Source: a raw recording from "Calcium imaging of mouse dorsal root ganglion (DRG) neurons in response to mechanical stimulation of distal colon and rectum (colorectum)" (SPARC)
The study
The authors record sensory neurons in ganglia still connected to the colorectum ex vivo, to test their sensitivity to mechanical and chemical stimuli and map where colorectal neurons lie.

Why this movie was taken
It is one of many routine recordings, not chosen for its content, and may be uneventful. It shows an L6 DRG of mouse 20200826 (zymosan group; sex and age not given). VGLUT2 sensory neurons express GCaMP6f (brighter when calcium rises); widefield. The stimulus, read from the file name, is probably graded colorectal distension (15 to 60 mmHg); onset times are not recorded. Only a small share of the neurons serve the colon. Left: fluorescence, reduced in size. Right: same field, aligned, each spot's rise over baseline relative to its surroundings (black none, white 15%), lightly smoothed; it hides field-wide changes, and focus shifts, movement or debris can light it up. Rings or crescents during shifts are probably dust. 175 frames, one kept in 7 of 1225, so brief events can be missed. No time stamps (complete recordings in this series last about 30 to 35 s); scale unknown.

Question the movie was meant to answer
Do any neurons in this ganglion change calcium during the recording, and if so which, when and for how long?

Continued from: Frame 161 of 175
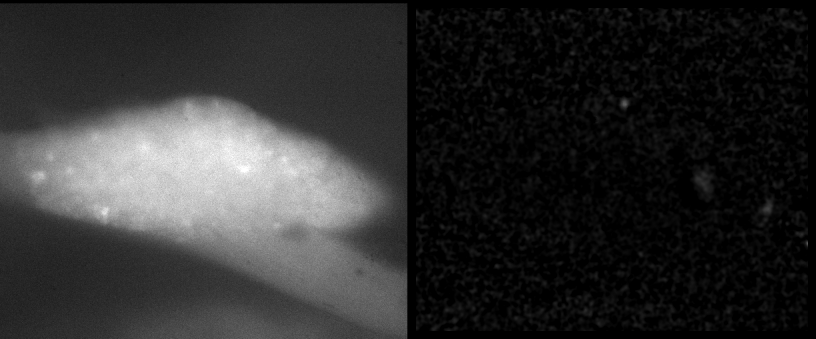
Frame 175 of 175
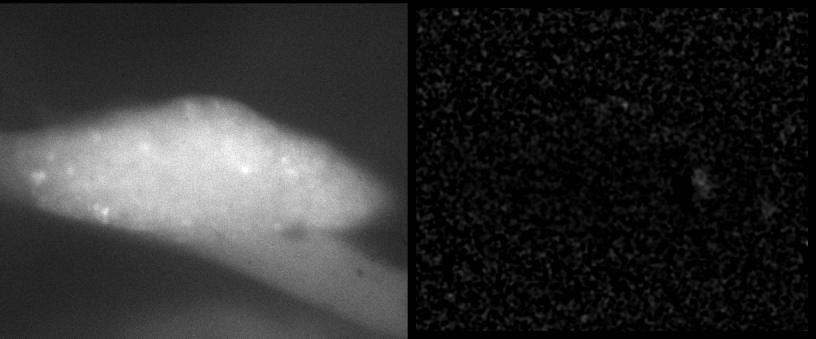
The crest neuron has nearly finished returning to baseline, probably because its spiking has stopped and pumps and buffers are clearing the remaining calcium. Its compact signal is still clear at frame 163, weak by 166 and barely detectable by 170, bringing the whole rise and fall to about 11 to 12 s at the usual recording length. Its soma remains slightly brighter than between the earlier episodes, so clearance may not be quite complete. The speck at 175 is little stronger than that frame's increased noise, so it does not show renewed firing.

The diffuse trunk-end patch persists beside its dark flank while the crest cell fades, so the two are not linked; displaced glow remains likelier there. The tip patch weakens. The ganglion stays still near its starting position.

No new neuron is recruited. The crest cell and the smaller marginal neuron remain the best candidates, each with two prolonged episodes. The trunk-end soma, raised during each displacement and fading after each return, and the soft neuron beside the crest cell are plausible further responders. Without a pressure trace, none can be confirmed as a colon afferent, and a contribution from movement is not excluded.

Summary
VGLUT2 sensory neurons relay signals from peripheral tissue to the spinal cord. In colorectal afferents, wall stretch opens mechanically gated channels. Spikes that reach the soma admit calcium and brighten GCaMP6f, and the signal fades as calcium is cleared.

The ganglion is displaced four times, at about frames 8 to 35, 41 to 65, 85 to 97 (weakly) and 106 to 130. Three other distension recordings of this series shift at nearly the same frames, with a third step from about 73, and a mucosal-flow recording shows no such steps. These are therefore probably four distension steps, matching the 5 s steps of 15 to 60 mmHg in a closely similar preparation (PMC6513768), the third seen late and weakly here.

Most neurons showed no local rise. Times below assume the usual recording length. In the first episode a soft marginal neuron was raised at about frames 10 to 33 (2 to 7 s), with a brief rise in the crest neuron beside it (14 to 23). In the second the crest neuron rose at 43 (8 to 9 s) and faded by 74, while a different, smaller marginal neuron climbed from 43 and faded by about 82 (16 s). After weak rises at 87 to 105, the crest cell rose abruptly at 108 to 110 (about 22 s) and the smaller neuron by 116. The smaller one faded by 146 (29 s), the crest cell by about 170 (34 s). A trunk-end soma rose during every displacement and faded after each return.

Sustained spiking probably drove the prolonged rises. The tapered-end spot and the diffuse trunk-end and tip patches are doubtful.

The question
Partly answered. Two neurons near the convex margin probably changed calcium. The crest cell is the stronger candidate, at frames 43 to 74 (about 6 s) and 108 to 170 (about 11 to 12 s), the latter outlasting the return of the ganglion by about 8 s. The smaller marginal cell was raised at about 43 to 82 and 108 to 146 (about 7 to 8 s each). A second recording of the same ganglion at another focus shows a neuron at the smaller cell's place raised in the second and fourth steps again, and a compact soma at the soft neuron's place that is raised in those same two steps. This supports both as real cells.

The trunk-end soma and soft neuron are plausible, and a mid-ganglion spot (about 37 to 79) is weaker. Movement is not fully excluded, but the main cells rise while the ganglion holds its position and fade over 1 s or more after a return that takes about 0.5 s, whereas edge signals follow the movement closely. The map's ceiling hides true peaks and brief events may be missed. Without a pressure trace, none can be called a colon afferent.

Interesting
1. Different cells answered different displacements: the soft neuron mainly the first, the crest cell strongly the second and fourth and briefly the others, the smaller neuron only the second and fourth, the trunk-end soma all four. Different stretch thresholds and adaptation could explain this. Confidence is low to moderate, because the soft neuron lies out of focus here and did not answer the first step in the other recording. Synchronised pressure steps, repeated with a calcium-insensitive reference fluorophore, would test it.

2. The crest cell stayed high for several seconds after the fourth displacement ended and fell in stages, although it faded within about 2 s after the second. Afterdischarge following a strong stretch, possibly promoted by inflammation, could explain this. Confidence that the signal outlasts the displacement is high; in its cause, low. Unclipped traces at full frame rate, single-fibre recordings and saline controls would help.

3. The second and fourth displacements were the largest, and they drove the two marginal cells most. Distension may pull on the nerve and drive the cells, or traction on the nerve might itself excite axons. Confidence in the association is moderate, in its cause low. Comparing displacement with pressure, moving the ganglion without distending the gut, and blocking conduction between gut and ganglion would separate these.

